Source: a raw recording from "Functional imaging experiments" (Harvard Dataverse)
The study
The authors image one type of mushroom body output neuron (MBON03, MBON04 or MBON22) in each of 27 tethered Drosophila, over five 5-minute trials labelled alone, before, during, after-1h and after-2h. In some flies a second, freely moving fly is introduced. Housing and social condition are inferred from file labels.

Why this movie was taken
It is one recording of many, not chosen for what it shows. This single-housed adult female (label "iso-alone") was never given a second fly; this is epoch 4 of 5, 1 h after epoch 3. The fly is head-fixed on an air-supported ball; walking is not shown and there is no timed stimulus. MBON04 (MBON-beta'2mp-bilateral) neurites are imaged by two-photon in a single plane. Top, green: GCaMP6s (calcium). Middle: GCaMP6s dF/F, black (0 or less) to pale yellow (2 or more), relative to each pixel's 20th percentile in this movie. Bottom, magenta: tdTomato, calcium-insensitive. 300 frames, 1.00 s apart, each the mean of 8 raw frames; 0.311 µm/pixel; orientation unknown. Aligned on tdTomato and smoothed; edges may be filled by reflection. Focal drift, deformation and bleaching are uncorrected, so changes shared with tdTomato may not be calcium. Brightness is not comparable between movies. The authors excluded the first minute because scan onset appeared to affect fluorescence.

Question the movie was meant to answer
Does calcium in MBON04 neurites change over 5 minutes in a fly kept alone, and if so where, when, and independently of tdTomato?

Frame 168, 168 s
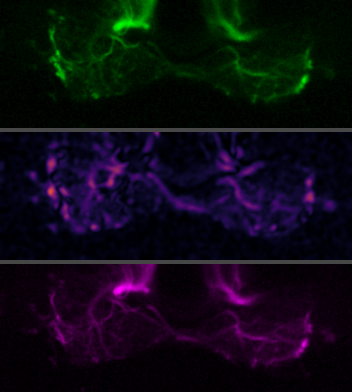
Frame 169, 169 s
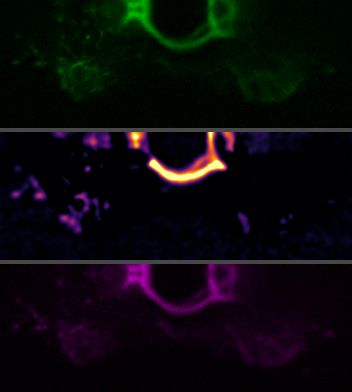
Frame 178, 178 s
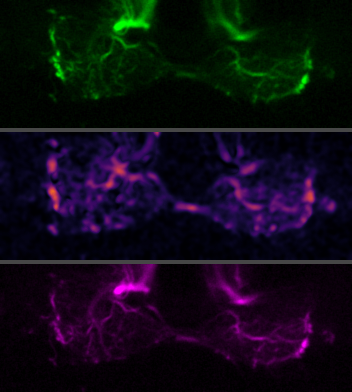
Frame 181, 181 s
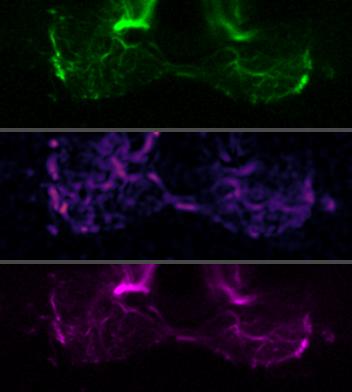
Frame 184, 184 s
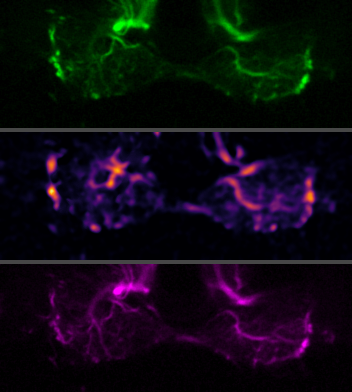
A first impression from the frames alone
MBON04 calcium is high while the brain's displacement rhythm is paused and drops within seconds as the rhythm resumes. Seen: excursions stop at about 135-167 s. In that window GCaMP6s rises in the crossing neurites and both meshes with little tdTomato change. It stays raised through 188 s, then is lower when the tissue returns from the 189-190 s excursion. The earlier weak, irregular stretch (about 40-60 s) also holds two smaller calcium rises. The regular stretch after about 190 s is the quietest. Inference: one internal state (arousal, walking or a sleep-like state) may set both MBON04 drive and the body pump. The relation is imperfect, because calcium was also raised at 74-78 s and after the 169 s excursion. There is only one long pause, and the section differs during it, so coincidence and depth remain live alternatives.

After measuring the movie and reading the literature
Fly memory-output neuron brightens when brain rhythm pauses
In one fly, the brain shifted out of the imaging plane about every nine to ten seconds, and calcium in a mushroom body output neuron was about 10 to 15 percent higher in 7 of 9 longer gaps between these shifts but in only 3 of 32 ordinary gaps.

Walking, proboscis movement, a calcium-insensitive green control and other flies could not be tested here, so what follows describes one fly and leaves the cause open.

This isolated female's brain leaves the imaging plane at intervals of about 9-10 s, seen in calcium-insensitive tdTomato. The rhythm is strong one and two hours after epoch 3 (74% and 54% of tdTomato PC1 power in 5-16 s), weaker in epoch 3, and not sustained in the first two trials. It is too slow for single heartbeats; a head, proboscis or gut motor programme is an inference.

In the two strongly rhythmic recordings, section-matched GCaMP/tdTomato was high in 7 of 9 gaps of at least 12 s and in 3 of 32 shorter gaps. In the main movie beats stop at 133 s, one occurs at 168 s, and regular beats restart at 188 s. Calcium is up about 15% over both arbors and 30% in the crossing neurites, against regular-stretch frames with nearly identical tdTomato images. Green rises 17-30% there while red rises 1-4%; trunks rise only 3-6%. The reader's timing needs a correction: the lone 168 s excursion does not lower calcium; regular beats do coincide with its fall.

Could processing have made this? Averaging eight raw frames can blur the beat itself, but not raise frames lying between beats for tens of seconds. The dF/F panel was not used. The single plane is the real risk. The image match is sensitive to section (r=-0.94) and the rise holds in 7 of 7 tdTomato PC1 bins, so section is unlikely but not excluded.

Rhythm amplitude and ratio correlate at -0.82 and -0.85, or -0.72 and -0.63 after matching; all beat phase-randomised nulls. At 3 of 3 exits from a regular stretch, calcium rose 0-5 s after the last beat, before the next was due. That speaks against simple release from beat-linked suppression, though it was found retrospectively.

Against: interval- and height-based tests are not significant in the main movie; one long gap shows no rise and another falls just short; a rise at 73-80 s did not stop the beats; 'during' is not significant and 'alone', lacking the rhythm, has the opposite sign.

A shared state, with quiescence giving a regular rhythm and low MBON04, is the best reading at about even odds. The nearest paper opened shows that activating the MBON04-containing group suppresses sleep. The relation between its spontaneous calcium and a displacement rhythm is what remains as new. The source paper was not found. The deposited treadmill traces are the next test.

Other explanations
1. Section artefact (about 0.15). For: section differs between states; the ratio varies a few percent within each beat; after-2h 255-272 s is matched only at 0.990. Against: similarity is sensitive to section (r=-0.94), and the rise persists in 7/7 PC1 bins. A single plane cannot exclude a residue.
2. Beats suppress MBON04 and gaps are release (about 0.15). For: the ratio dips 3-6% after regular beats. Against: the rise overshoots ordinary recovery (+0.12 against about 0) and begins before the missed beat; small regular beats at 156-201 s of after-2h go with low ratio.
3. MBON04 inhibits the rhythm (about 0.1). For: timing order at 3/3 onsets. Against: the rise at 73-80 s of the main movie did not stop the beats; no manipulation.
4. Coincidence of slow signals (about 0.1). For: few independent pauses. Against: both movies beat phase-randomised nulls.
5. Bleaching, scan onset or green offset (under 0.03): rises after 60 s are reversible and absolute tissue-free green hardly changes.

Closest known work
Nearest: PMC4273436 (opened). Activating drivers for the glutamatergic M4/M6 group, which includes MBON-beta'2mp_bilateral, suppresses sleep. Same neuron group and arousal link; differs in being activation of several cell types, with no spontaneous calcium and no brain movement. Left as new: spontaneous MBON04 calcium being higher when a slow brain-displacement rhythm is interrupted, in one fly.
PMC10881036 (opened): rhythmic proboscis extension and antennal movement in tethered flies, periodicity more common in sleep. Differs: no MBON calcium; its periodic extensions are under 6 s apart, against about 9.5 s here.
PMC10168698 (opened): walking changes activity brain-wide; a possible common cause, not this relation.
PMC6986700 (opened): activating other MBON types reduces proboscis extension; its list of effective types does not include MBON04.
PMC7606933 (abstract only): bumblebee mushroom body extrinsic neurons correlate with behavioural state.

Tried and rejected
Results against or not supporting the reading: interval against ratio within interval rho 0.19 (p=0.42) in after-1h, 0.54 (p=0.014) in after-2h; next gap against post-beat ratio rho 0.04 (p=0.87) and 0.44 (p=0.05); excursion height against preceding ratio rho -0.26 (p=0.23) and -0.57 (p=0.007). Two of nine long gaps are not high: main 254->267 s (-0.02) and after-2h 232->246 s (0.054, just under threshold). Three of 32 short gaps are high: main 71->78, 188->198, after-2h 252->260 s. The main-movie rise at 73-80 s came with continuing, weaker beats. Trunks rise only 2-6%. Green in the gap between trunks rises 15% of a very small base in the main movie (0.001 absolute, red 4%), and green below the arbor in after-2h rises 9% of a small base with red up 5%; neither matches the mesh in absolute size. 'during' not significant; 'alone' opposite sign. Lead from cross-correlation is unresolvable with a 21 s amplitude window. Behaviour movie unavailable; other flies, ball traces and a GFP control not available.

